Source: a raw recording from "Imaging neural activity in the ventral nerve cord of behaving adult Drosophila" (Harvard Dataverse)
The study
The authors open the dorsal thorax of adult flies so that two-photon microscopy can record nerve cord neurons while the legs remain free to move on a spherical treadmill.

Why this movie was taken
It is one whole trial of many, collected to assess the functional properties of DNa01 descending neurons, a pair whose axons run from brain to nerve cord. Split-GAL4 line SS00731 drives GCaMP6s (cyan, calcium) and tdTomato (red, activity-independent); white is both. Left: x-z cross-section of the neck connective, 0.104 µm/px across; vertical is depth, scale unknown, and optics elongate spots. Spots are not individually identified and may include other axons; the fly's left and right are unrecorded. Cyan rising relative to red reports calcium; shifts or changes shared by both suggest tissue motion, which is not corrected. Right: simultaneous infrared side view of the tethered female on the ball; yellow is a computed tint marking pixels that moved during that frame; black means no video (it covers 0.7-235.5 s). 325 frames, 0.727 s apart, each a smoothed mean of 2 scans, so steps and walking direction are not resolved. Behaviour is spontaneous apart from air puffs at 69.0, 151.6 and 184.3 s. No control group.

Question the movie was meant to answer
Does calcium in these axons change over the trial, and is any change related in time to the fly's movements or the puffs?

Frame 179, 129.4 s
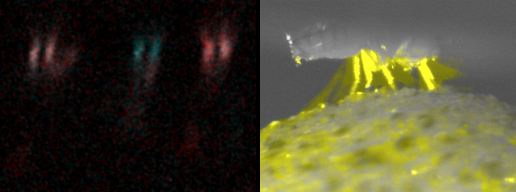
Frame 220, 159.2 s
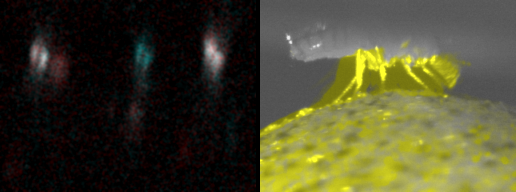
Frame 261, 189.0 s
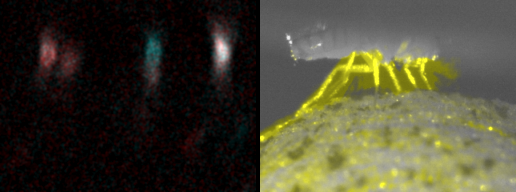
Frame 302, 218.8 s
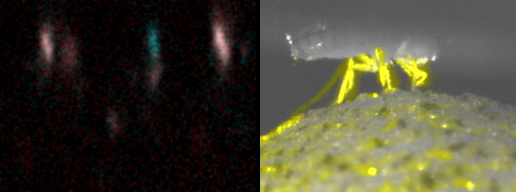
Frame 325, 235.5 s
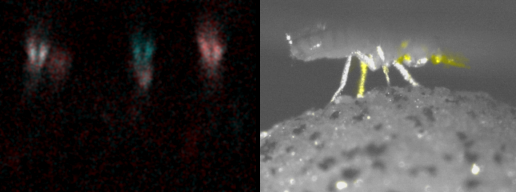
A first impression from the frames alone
The two lateral axons swap dominance after a brief slowing of the ball, as if the command were reset to the other side. Frames: the axon beside the dim neighbour is the richer in GCaMP up to about 213 s. The ball then slows with the legs gathered. By 215.1 s this axon leans toward tdTomato while its opposite has become strongly GCaMP-rich, with the ball driven again. Similar changes of favoured side occur around 36-38 s, 82-85 s and 165-169 s. Because one side rises while the other falls, shared brightness change, bleaching or a common gain change fits poorly. Established: other work links DNa01 to steering, through the right-left difference in its activity. Inference: short pauses may be moments when a new turn direction is chosen, so the imbalance would be reassigned at pauses more often than mid-bout. Turning is not measured, and the axons are not proven to be DNa01.

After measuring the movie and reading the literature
Steering axons swap sides, not specially at pauses
Two nerve fibres thought to steer a walking fly do trade places in activity near the end of this recording, but across four recordings from three flies 44 of 75 such swaps fell near a slowing when 43 were expected by chance, so we found no sign that pausing resets the favoured side.

Two things the claim needs could not be tested: whether the fly turned, since yaw is absent and my attempts to estimate it were inconsistent, and whether these profiles are DNa01. The test that could be run, whether swaps gather at pauses, came out negative.

DNa01 is a pair of descending neurons, one per side, linked to walking and steering. The first reader saw the two lateral axons exchange dominance around 213-217 s after the ball slowed, and proposed that pauses are when a new turn side is chosen.

The exchange is real. The left-hand axon's green/red ratio fell from 1.61 to 0.64 between frames 293 and 299, while the other went from 0.94 through 0.85 to 1.19. Red stayed in its normal range, the dim neighbour fell only modestly, and narrow windows agree, so motion, two-scan averaging or spill is unlikely to have made it. Its link to slowing is weaker: the slowing lasts one frame, the falling axon may already be dipping the frame before, and a complete stop at 217.4 s leaves the favoured side unchanged. Of the three other episodes named, one is a clear swap.

Across four movies from three flies, 44 of 75 flips fell within two seconds of a slowing, against 43 expected; no movie was significant. Across complete stops the favoured side was kept in 29 of 48, against 29.4 expected. The near-slowing test has little power in this movie (0.24 if half the flips were pause-linked), because three-quarters of its frames lie near a slowing. A stricter test, the two seconds after slowing onset, has good power for flips in that window (0.74-0.99) and was also negative, but would miss later ones.

Some measurements lean the other way. Here 17 of 20 flips lie near slowings (85% versus 74%, p 0.12), and the side was kept over only 8 of 19 stops (p 0.049, uncorrected; 0.20 on a linear scale). A few before-after correlations around slowings are also low. The other movies kept side in 21 of 29 stops. So a strong general reset is disfavoured; a weak or fly-specific one is not excluded. Separately, one axon tends to lead after restarts in all four movies on a log scale, two on a linear scale; baseline effects may contribute.

The imbalance itself is published. The source paper reports moderately correlated axons, active in walking, each tied to turns to its own side. The nearest paper, PMC12279373, relates the DNa01 difference to rotation and shows cells hyperpolarised at brief stops. Only the negative pause count is left as new. Raw ball tracking would settle whether this swap matches a change of turn.

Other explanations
(1) Pause resets the favoured side, about 10%. For: 17 of 20 main-movie flips lie near slowings (0.85 versus 0.74; this direction, not significant, low power); in the main movie sign is kept over only 8 of 19 complete stops (0.42 versus 0.61 shifted, p 0.049 uncorrected; pre/post r -0.12 versus 0.21, p 0.085; linear scale p 0.20 and 0.066). Counting slowings as well as stops, sign kept p is 0.38 log and 0.32 linear, while r is lower than shifted at p 0.098 log and 0.030 linear; other2 slowings also give r p 0.036 on log (0.24 linear). Against: other movies keep sign over 11 of 14, 5 of 9 and 5 of 6 stops, pooled at chance.
(2) One axon leads at restart from rest. Log asymmetry after restart exceeds shifted data in 4 of 4 movies (0.70-0.87 versus 0.40-0.49, p 0.000-0.010); linear p is 0.056, 0.000, 0.043, 0.118. Post hoc; logs inflate low baselines, and unequal decay persists through short stops.
(3) Motion, focus, averaging or neighbour spill, under 3% for this episode: red is stable and narrow windows agree.
(4) Calcium decay of the left axon after a drop in drive: explains part of the left fall (tau about 3.9 s, against 1.8-2.1 s at full stops), not the right axon's rise from 0.85 to 1.19.

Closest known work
Nearest: PMC12279373 (opened at passages). Electrophysiology: DNa01 right-left difference relates to rotational velocity; DNa02 copies anti-correlated during turns; cells hyperpolarise when the fly briefly stops; see-saw model; DNa02 carries latent steering drive during immobility. Same: bilateral imbalance and its fall at stops. Differs: no reset at pauses in the passages read.
PMC6197219 (source, opened): same line and preparation; side-specific events go with turns.
PMC12778575 (opened at passages): calcium imaging with the same split-GAL4 combination; right-left difference linear with rotational velocity; stop transitions excluded from heat maps and binned plots, not from the filters.
PMC9605690 (opened at passages): turn-encoding descending populations; cites DNa01 asymmetry.
Not opened, search abstract only: PMC4841782 (zebrafish alternating turn states), PMC4205811 (saccadic turns in walking flies).
What is left as new: only the negative count around pauses.

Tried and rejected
Yaw proxies from the side view (motion blur or tint, lower relative to upper ball) are inconsistent. Tint correlates with imbalance in one movie (fly 4, 1526; r about 0.3-0.4, p 0.00-0.02 at several lags), is weakly opposite in the main movie (r about -0.2, p 0.06) and unclear in the rest; isolated blur correlations (p 0.00-0.05) in the two fly 4 movies have opposite signs. With no ground truth this does not test steering.
Linear and log scales, two pause thresholds, two windows and four flip thresholds were run; none shows significant clustering of flips at pauses.
Matched mid-bout windows made main-movie stops look strongly resetting (same sign 0.42 versus 0.80, r -0.12 versus 0.58), but those windows overlap and the contrast is absent or reversed in the other movies, so I relied on circular shifts.
Averaging: each frame is a smoothed mean of two scans, which doubles the profiles when tissue moves. Both channels are averaged alike, so it could blur a change over about a frame but not make a ratio swap lasting several frames.

